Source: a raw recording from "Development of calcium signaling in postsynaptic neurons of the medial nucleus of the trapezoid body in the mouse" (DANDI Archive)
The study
The medial nucleus of the trapezoid body (MNTB) is an auditory brainstem relay of glycinergic neurons, each driven by a giant glutamatergic synapse, the calyx of Held. The authors imaged calcium in brainstem slices from mice aged one day to three weeks, spanning hearing onset at about day 12, while giving transmitter receptor agonists or trains of electrical stimuli.

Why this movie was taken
It is one of many recordings made to compare ages and receptors, and was not selected for what it shows, so it may be uneventful. The slice is from a male mouse at postnatal day 14; DHPG, an agonist of group I metabotropic glutamate receptors, was applied, but its time and dose are not stored. Widefield GCaMP fluorescence (brighter when calcium rises), 199 frames about 3 s apart, 0 to 594.7 s; scale not recorded. Left: fluorescence, not corrected for bleaching. Right: smoothed change from the first 40 s, roughly corrected for bleaching; dark grey is none, black -9.5%, white +28.5%. Background was not subtracted and motion not corrected. On the right, paired light and dark edges suggest tissue movement, slowly darkening cells may be bleaching, and horizontal bands or uniform shifts may be optical. Pixels are binned 4x4; the view may be rotated or mirrored.

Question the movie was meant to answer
Does calcium change in MNTB neurons at this age when DHPG is applied, and if so in which cells, when and for how long?

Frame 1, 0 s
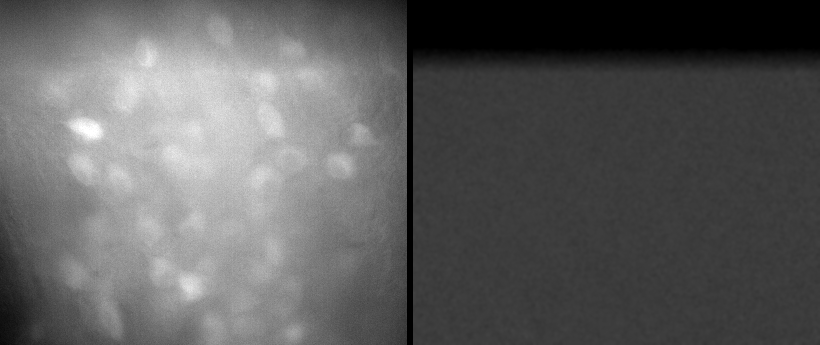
The MNTB neurons here sit in a slice taken about two days after hearing onset, when each cell body is normally driven by one calyx of Held. In the intact brain, the calyx releases glutamate, fast AMPA receptors fire the neuron almost one-for-one with its input, and the neuron sends glycinergic inhibition to other auditory nuclei. Calcium enters mainly through voltage-gated channels and glutamate receptors, then is buffered, pumped out or stored in the endoplasmic reticulum. DHPG bypasses the calyx's fast transmission and tests a slower route: group I receptors (mGluR1 and mGluR5) couple through Gq and phospholipase C to IP3, which can release stored calcium, and in other neurons they can also open cation channels. The movie asks how much of that pathway still works at this age.

The neurons appear to be at baseline: a few dozen rounded or oval somata glow over diffuse light from neuropil and out-of-focus cells, and the change map is flat across them; the dark band along one edge spans tissue and cells alike, so it is probably optical. One soma is far brighter than its neighbours, but one frame cannot separate high resting calcium from strong GCaMP expression or, possibly, poor health.

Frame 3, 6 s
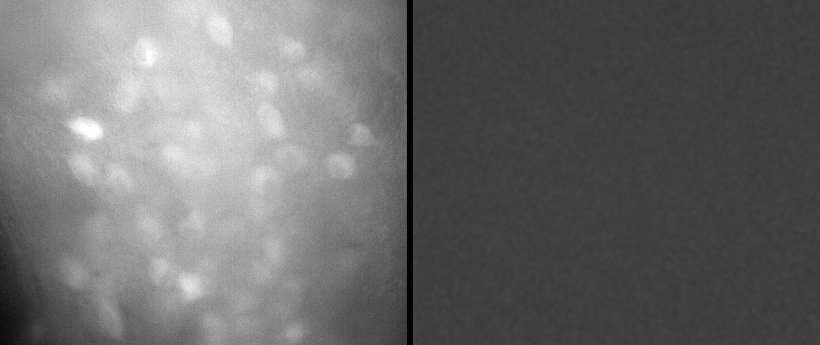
The MNTB neurons stay at resting calcium over these 6 s. With the shading gone, the change map is flat over somata and neuropil alike, so no cell shows a rise that could be read as a response to DHPG. The dark band widened at 3 s and had cleared by 6 s, dimming cells and the tissue between them together along a straight edge. The somata beneath it reappeared with the same outlines, which supports the earlier optical reading: their apparent brightening is returning light, not calcium entry or release.

This quiet is plausible, because slicing cuts the neurons off from the cochlea, and the calyces probably fire little without that drive. Frames 3 s apart could miss brief, spike-driven transients, but a slow, store-fed rise lasting many seconds should be detectable. The very bright soma also holds steady, so its brightness is not a passing transient; high GCaMP expression or chronically raised calcium both remain possible.

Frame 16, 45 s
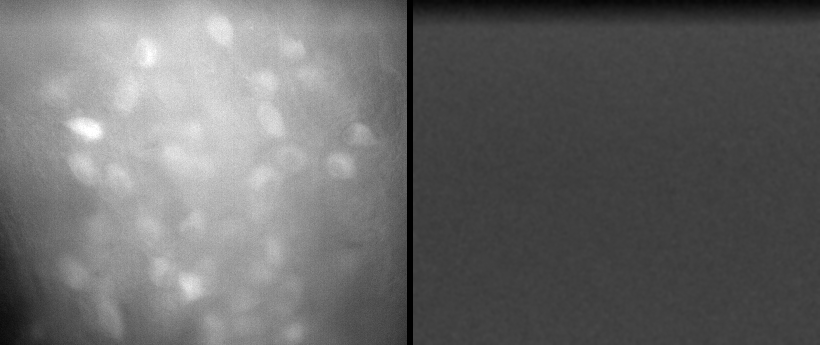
The MNTB neurons stay at resting calcium through 45 s: no soma brightens against its surroundings, and the neuropil between them is equally flat. The shading returned between 27 and 33 s, cleared by 36 s and is back along the edge at 45 s, again dimming cells and tissue together, so neurons near that edge cannot be judged in those frames.

Because the first 40 s also define the reference, a steady offset would be hidden, but a cell that rose and fell within that time should still stand out. The neurons therefore show no sign of large, slow, spontaneous calcium waves. Their store release and calcium entry are probably balanced by pumping and reuptake, although diffuse out-of-focus light would dilute small changes. Since the time of DHPG application is unknown, this quiet most simply suggests that the drug has not yet acted; it does not show that the mGluR pathway is absent.

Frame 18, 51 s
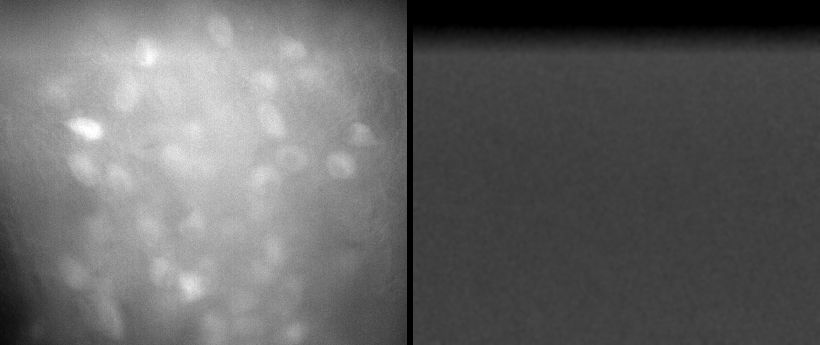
The MNTB neurons remain at resting calcium from 45 to 51 s. Somata in the middle of the field, including the very bright one, stay flat against the surrounding neuropil throughout, so no DHPG response has appeared in the cells that can be judged.

The deep loss of signal at 48 s is not a fall in calcium. It dims somata and neuropil together from two opposite edges, with straight borders, and by 51 s it has largely retreated, leaving the same cells with the same outlines. A real drop would follow individual cells, and neurons already near resting calcium have little room to fall. Reduced illumination or detection is the likelier cause.

Neurons under the remaining band still cannot be assessed. Elsewhere, the steadiness argues against a slow store-fed rise having begun, but it cannot distinguish DHPG not yet arriving from weak mGluR coupling at this age.

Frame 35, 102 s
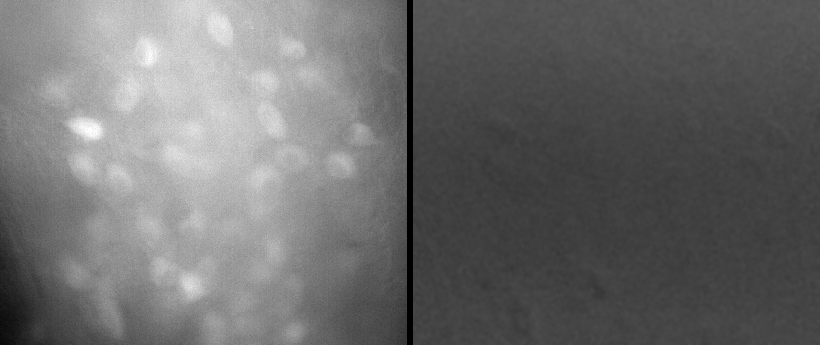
The MNTB neurons still hold resting calcium from 51 to 102 s. No soma stands out as a bright, cell-shaped spot on the change map, so neither store release nor calcium entry has visibly begun. The somata near the shaded edge can now be judged too: when the shading is clear, at 60, 78 and 102 s, they show no rise above the neuropil around them.

The lighter tint growing on that side of the change map is not a calcium signal. In the uncorrected fluorescence, edge and middle have both faded by about 1%, so the tissue there has gained no light; the bleaching correction probably overcompensates a region that is often shaded. Faint streaks and small dark marks among the lower somata have also emerged gradually. They fit a slow drift of the slice, which so far amounts to only about 2% of a soma's width, perhaps with some bleaching, rather than falling calcium.

The quiet now covers most of the visible neurons, but it still cannot separate DHPG not yet arriving from weak receptor coupling.

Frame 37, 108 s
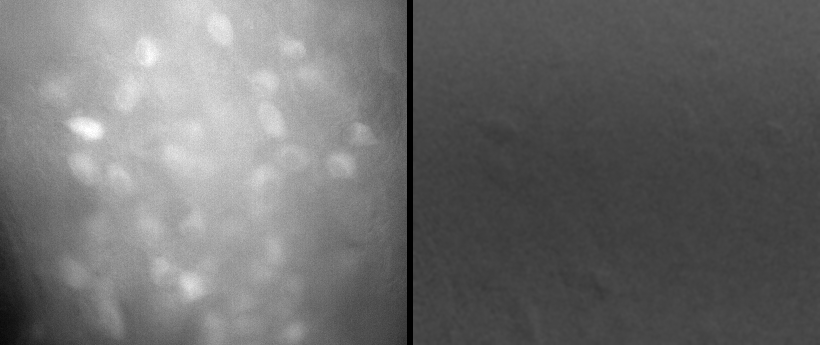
The MNTB neurons remain at resting calcium from 102 to 108 s, with no soma rising above its surroundings. The dimming at 105 s again takes cells and neuropil together from two opposite edges and is gone one frame later, so it is the same optical loss as at 48 s. Neurons in the unshaded middle stay flat throughout, and those that were covered return at about their earlier brightness.

Faint light and dark edges now lie beside several somata, including a slightly dark patch at the very bright one. Such edges suggest that the slice is shifting or changing focus slightly, perhaps with some bleaching in the brightest cell; calcium release would instead fill a soma with added signal. Slow drift can accompany a change of bath flow, but nothing here shows that DHPG has arrived. A store-fed rise large enough to stand out from the diffuse background has still not begun.

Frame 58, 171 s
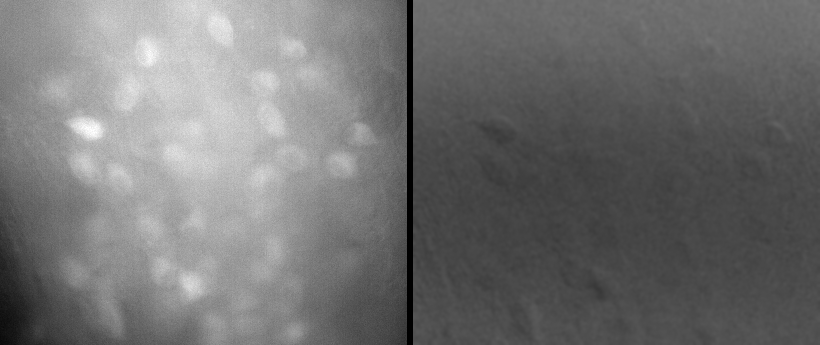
The MNTB neurons show no calcium rise from 108 to 171 s: no soma fills with added signal, so any DHPG-driven store release remains absent or too small to stand out from the diffuse background.

The thin light crescents growing at the borders of several somata lie on the same side, with darker areas opposite. The whole field is drifting in that direction, by now about 4% of a soma's width, which explains a shared direction that independent calcium changes would not have. The very bright soma has darkened slightly more on the change map. Drift and bleaching probably explain this, although a small fall from raised resting calcium cannot be excluded.

The tissue as a whole brightens by about 0.5% between 132 and 141 s, then resumes fading. The added light is no greater where GCaMP is brighter, so it looks more like extra background light, perhaps from a change of bath fluid or illumination, than a calcium rise in neurons or neuropil. Shading at 117, 138 and 144 s was again optical, and the covered neurons return without a cell-specific rise. The deepening tint toward that edge is absent from the uncorrected fluorescence.

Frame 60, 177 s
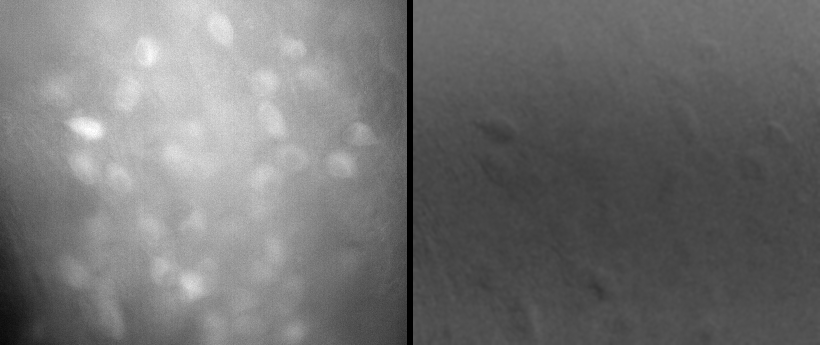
The MNTB neurons remain at resting calcium from 171 to 177 s, with no soma filling with added signal, so a DHPG-driven rise is still not detectable. The dimming at 174 s takes cells and neuropil together and clears by the next frame. The covered neurons return in place without a rise of their own, as after the earlier optical losses.

The light crescents still lie on the same side of several somata, and one beside an oval soma is slightly clearer at 177 s. A rim this thin, with a darker cell body beside it, fits a small shift or focus change better than calcium release, which should spread through the cytoplasm.

Several somata have a dimmer interior, probably because GCaMP is largely excluded from the nucleus. The very bright soma looks evenly filled, and almost none of it is now saturated. In acute slices of neonatal cortex, injured neurons with raised calcium let GCaMP into the nucleus and look filled in this way [PMC11232372]. Strong expression is also possible, and out-of-focus light could hide a dim nucleus.

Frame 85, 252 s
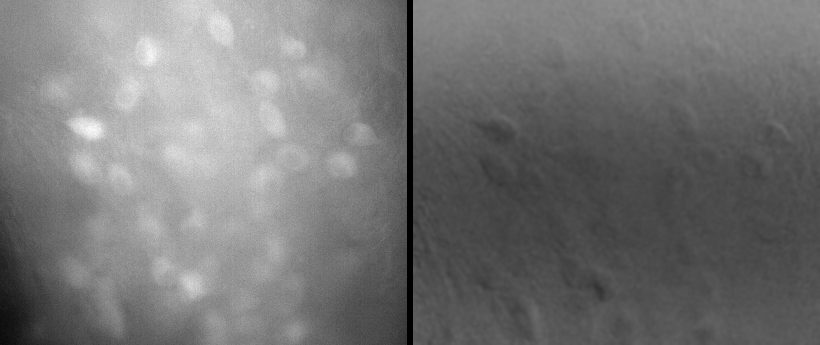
The MNTB neurons still show no calcium rise from 177 to 252 s: no soma fills with added signal, so store release or calcium entry driven by DHPG remains undetected more than four minutes into the recording.

The somata instead reveal more of the slow drift, now about 6% of a soma's width. The very bright soma and two or three neighbours have darkened further on the change map, most with a light rim on one side, and a few pale somata look more ring-like, with a dimmer centre. When the drift is allowed for, the soma just below the very bright one has hardly dimmed, so its darkening is mostly displacement. The very bright soma itself has dimmed by nearly 1% against nearby tissue. Bleaching of its strong GCaMP signal is the simplest cause, although a modest fall in resting calcium cannot be excluded.

The tint toward the intermittently shaded edge also keeps growing on the change map, but the uncorrected fluorescence there has faded as much as in the middle, about 2%. That neuropil is therefore not gaining calcium signal.

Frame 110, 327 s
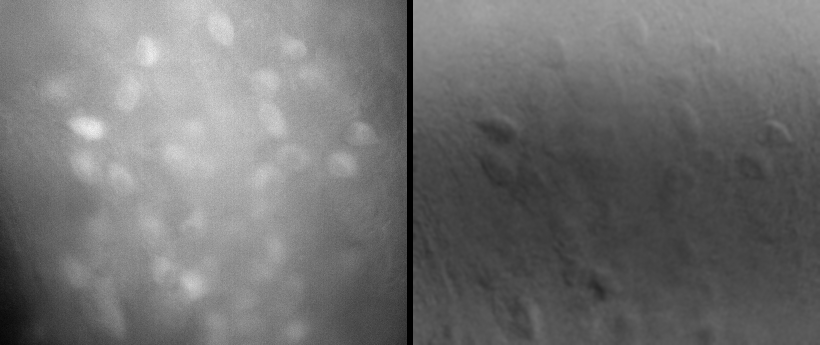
The MNTB neurons still show no calcium rise from 252 to 327 s: no soma fills with added signal, so DHPG-driven store release or calcium entry remains undetected past the midpoint of the recording. Weak receptor coupling at day 14 is plausible, because neurons that now follow a strong, fast calyx may rely less on slow mGluR signalling, but without the application time late drug arrival remains equally possible.

The existing changes deepen slowly. The very bright soma and a neighbour look a little darker, and another soma shows a dark ring around a paler centre. Because GCaMP is mostly cytoplasmic, bleaching or a focus shift would dim that ring, though a modest fall in calcium is not excluded.

The two-edged dimming of cells and neuropil has become frequent since 258 s, each time lasting one or two frames and leaving the middle lit; the covered neurons return without a cell-specific rise. The middle is the darkest part of the change map, but it has not bleached more: in the uncorrected fluorescence, edges and middle have all lost about 4%.

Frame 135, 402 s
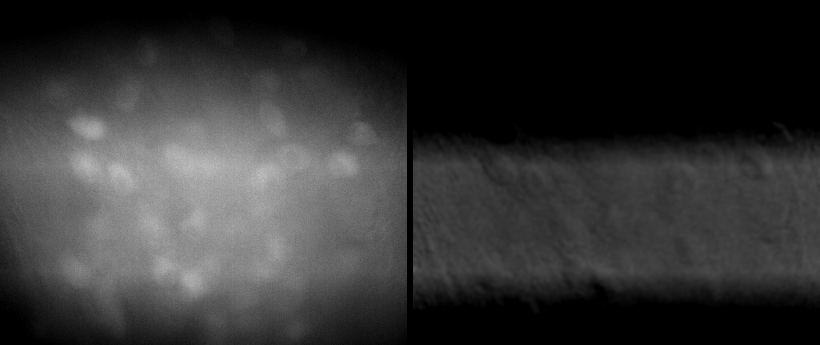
A neighbour of the very bright soma now gives the first cell-specific calcium rise, a small transient. It begins at about 354 s at the pole facing the bright soma, spreads faintly along the cell edge, peaks at 378 to 381 s at about 1.5% averaged over the soma, and has mostly gone by 396 to 402 s. It is plain on the change map at 375 s in full light and at 378 s under shading, and the slice barely drifts meanwhile, so neither light nor movement explains it.

A climb and fall of about 20 s each is far slower than the calcium entering with a single spike. Local IP3-driven store release from one part of the cell would fit, as would a burst of firing, calcium entry at a local input, or a signal in an overlying process. One cell cannot show that DHPG caused it.

As the transient fades, the very bright soma stops darkening and starts to lighten along one side, from about 390 s. Other somata in the lit middle stay flat or slightly dark. Neurons toward the edges, visible only when the shading lifts at 366, 375, 387, 390 and 396 s, show no cell-filling rise. The neuropil shows no spreading wave.

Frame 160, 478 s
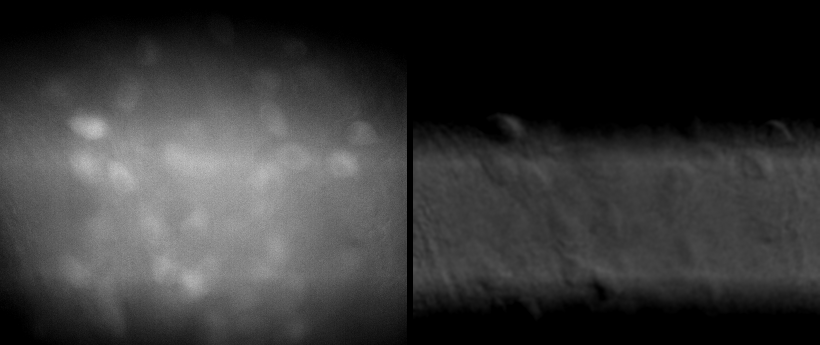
The very bright soma is now raising its calcium. Its rise, just begun at 402 s, reaches half its size at about 423 s, levels off by about 445 s at 4 to 5% above its earlier level, and is held to 478 s under shading and in full light. The gain is strongest along one side, about 7%, but the opposite side also brightens once the slow drift is allowed for. The slice shifts by only about 1% of a soma's width during the climb, and the total light from the cell and its surroundings increases, so movement cannot account for it.

A climb over about 40 s and a plateau could reflect store release followed by calcium entry, or failing calcium control in an already unusual cell.

The change is also extending beyond this soma. A diffuse patch beside it lightens from about 430 to 440 s, and the neighbour that had the brief transient begins a second, slower rise at about 463 s, reaching about 1% by 478 s. The patch has no sharp outline and could be an out-of-focus neuron, dendrites or glia. The soma lying closest below the very bright one stays flat, so this is neither a population response nor a simple spread to every nearby cell.

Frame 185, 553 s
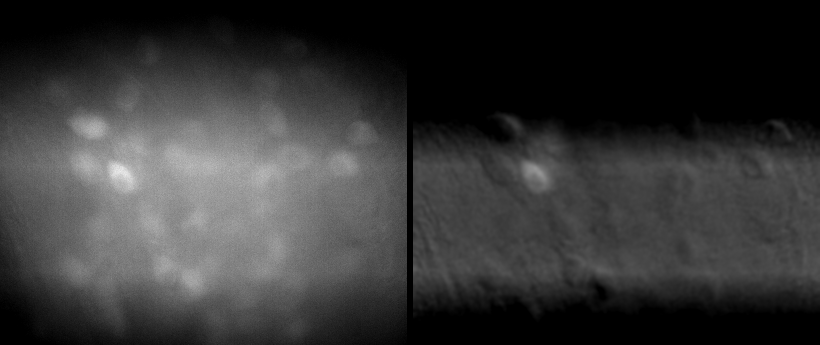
The neighbour of the very bright soma now shows the movie's clearest calcium rise. Already creeping up at 478 s, it steepens from about 487 s, passes half its size at about 505 s, slows after about 526 s and reaches about 9% by 553 s, still edging upward. The signal fills the cell body around a dimmer centre at first, as expected from cytoplasmic GCaMP around a nucleus. The cell lies in the continuously lit middle, and the rise persists as the shading lifts and returns, so neither light nor drift explains it.

A climb over tens of seconds that then slows fits mGluR-driven store release sustained by calcium entry. In striatal neurons, spontaneous mGluR5- and IP3-dependent rises can last up to 300 s and involve store-operated entry [PMC6927941]. Repetitive firing or failing calcium control could look similar.

The diffuse patch between this cell and the very bright soma keeps rising too, from about 2% to 5%, just ahead of the neighbour. The very bright soma gives back somewhat under a third of its gain but stays clearly raised at 553 s. Most other somata stay flat or dark: the response is a local, staggered group, not population-wide.

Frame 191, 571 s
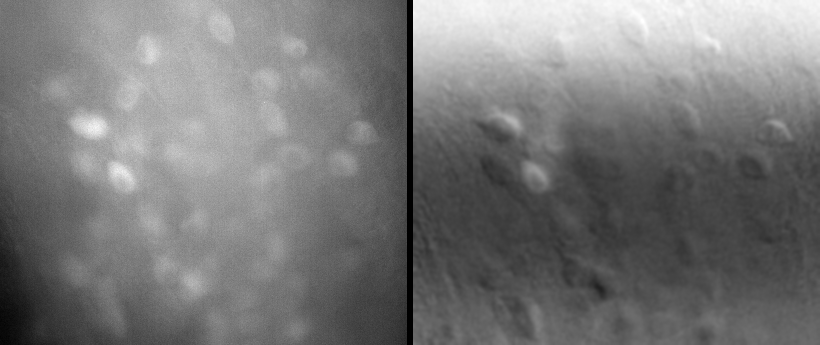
The neighbour of the very bright soma keeps its calcium raised through 571 s, more than 100 s after its slow rise began, and is still creeping up, from about 9% to 10%. Its cell body stays lighter than nearby neuropil whether the shading is present or lifted, so this plateau belongs to the cell. Released store calcium would normally be pumped out or taken back up over such a time, and MNTB somata carry the calcium pump PMCA2 [PMC5304411]. Continued entry therefore probably sustains the level, through store-operated, mGluR-linked or voltage-gated channels, although impaired clearance in a stressed neuron would look the same.

The very bright soma looks dark under shading, but allowing for shading and drift it remains about two-thirds of the way up its own rise. The diffuse patch between them holds at about 5%.

A third soma, on the far side of the neighbour, starts to rise at about 556 to 559 s and is about 1% brighter by 571 s. Neurons uncovered toward the edges show only rims or dark rings, so the elevation remains confined to one small group, but that group is still growing.

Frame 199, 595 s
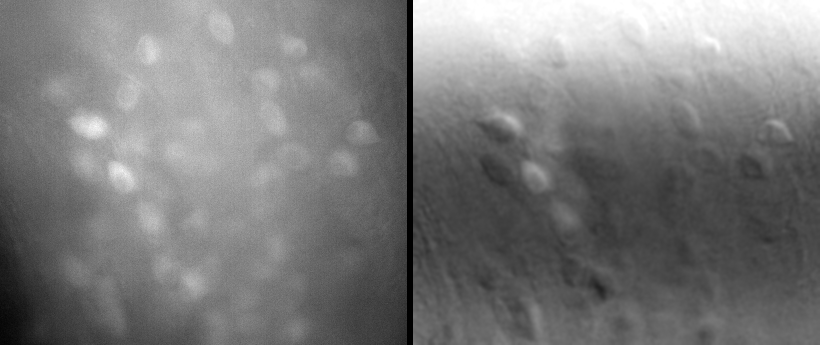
The third MNTB soma, next in line beyond the neighbour, is now clearly raising its calcium. Its signal grows from about 1% at 571 s to 4% at 595 s and is still climbing when the recording stops. It fills the slightly blurred cell body under shading and in full light, so returning light or a drifting edge is an unlikely cause.

The neighbour's calcium has levelled at about 10%, roughly 130 s after its slow rise began, which favours continued calcium entry or impaired clearance over a single store release. The diffuse patch holds at about 5%, and the very bright soma keeps about two-thirds of its gain.

The rises now run outward along a row: bright soma, diffuse patch, neighbour, third soma, each step between somata spanning roughly two soma diameters and taking over a minute. With MNTB somata about 13 to 14 µm across, estimated from their reported area [PMC5304411], that is near 0.4 µm/s, far below the 1.7 to 9.2 mm/min of spreading depolarization [PMC9410770]. Slow local spread of transmitter, potassium or a glial signal, differing mGluR coupling, or a patch of stressed neurons could produce this order. Most other visible somata show no comparable rise. The movie ends with sustained elevation in three neurons, but without the application time it cannot be assigned to DHPG.

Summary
MNTB neurons relay fast calyx of Held input, while group I mGluRs offer a slower route: Gq and IP3 release stored calcium, and calcium entry can prolong the rise. For about 350 s the neurons showed no detectable rise. Optical shading repeatedly dimmed cells and neuropil together, and a slow, coherent drift of the slice, about one seventh of a soma's width by the end, produced most rims. A small transient then appeared in one neuron at about 354 to 400 s, peaking near 380 s. Its unusually bright neighbour began to rise at about 390 to 396 s, levelled off by 445 s and stayed raised; drift is too small to explain this. A diffuse patch beside it followed from about 430 to 440 s. The first neuron rose again from about 463 s, passed half its size near 505 s and levelled at about 10% by the end. A third soma, next along, rose from about 556 s and was still climbing at 595 s. Most other somata stayed flat or darkened.

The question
The movie answers partly. Calcium rises in three MNTB somata and one diffuse patch at P14, out of a few dozen visible cells. Frame 375 s shows the transient, 427 and 448 s the bright soma, 502, 529 and 553 s the neighbour, and 583 and 595 s the third soma. None of the sustained rises ended, so durations are minimums: about 200, 130 and 40 s. Frames at 102 and 177 s show the earlier quiet. The rises cannot be assigned to DHPG, because the application time is not stored and there is no drug-free control. One hint exists: three other DHPG recordings gain field-wide light from roughly 140 to 320 s, in dim as well as bright tissue, as a change of bath fluid might cause, and this movie has only a 0.5% step near 138 s. If the schedule was shared, which is unproven, the rises began more than three minutes after drug entry and continued after its removal, which would argue against a direct, prompt response. Shading and 3 s sampling could hide brief or small responses elsewhere.

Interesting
1. The sustained rises ran in order along a row: half-size at about 423 s in the bright soma, 493 s in the patch, 505 s in the neighbour and 580 s or later in the third soma. At about 0.4 µm/s, assuming somata 13 to 14 µm across [PMC5304411], this is far slower than spreading depolarization, 1.7 to 9.2 mm/min [PMC9410770]. The soma closest below the bright one did not join, so simple diffusion to all neighbours is unlikely unless depth differs. Confidence in the order is high; that one cell triggers the next is a guess. Repeat with reversed bath flow, then with synaptic and gap-junction blockers.

2. The neighbour showed a brief transient at one pole about 80 s before its sustained rise. A local store release or input may have preceded loss of balance between entry and clearance; confidence is low. Remove external calcium during the plateau, deplete stores with thapsigargin or block mGluR1 and mGluR5, and test recovery on washout.

3. The very bright soma looked evenly filled, without the dim nucleus seen in several neighbours, and led the sustained rises. In neonatal cortical slices, GCaMP-filled neurons are calcium-loaded and associated with cell death [PMC11232372], so this patch may be stressed rather than selectively drug-sensitive. Confidence is moderate to low, because blur could hide a nucleus. Use confocal imaging with nuclear and viability dyes, and compare resting calcium with a ratiometric indicator.

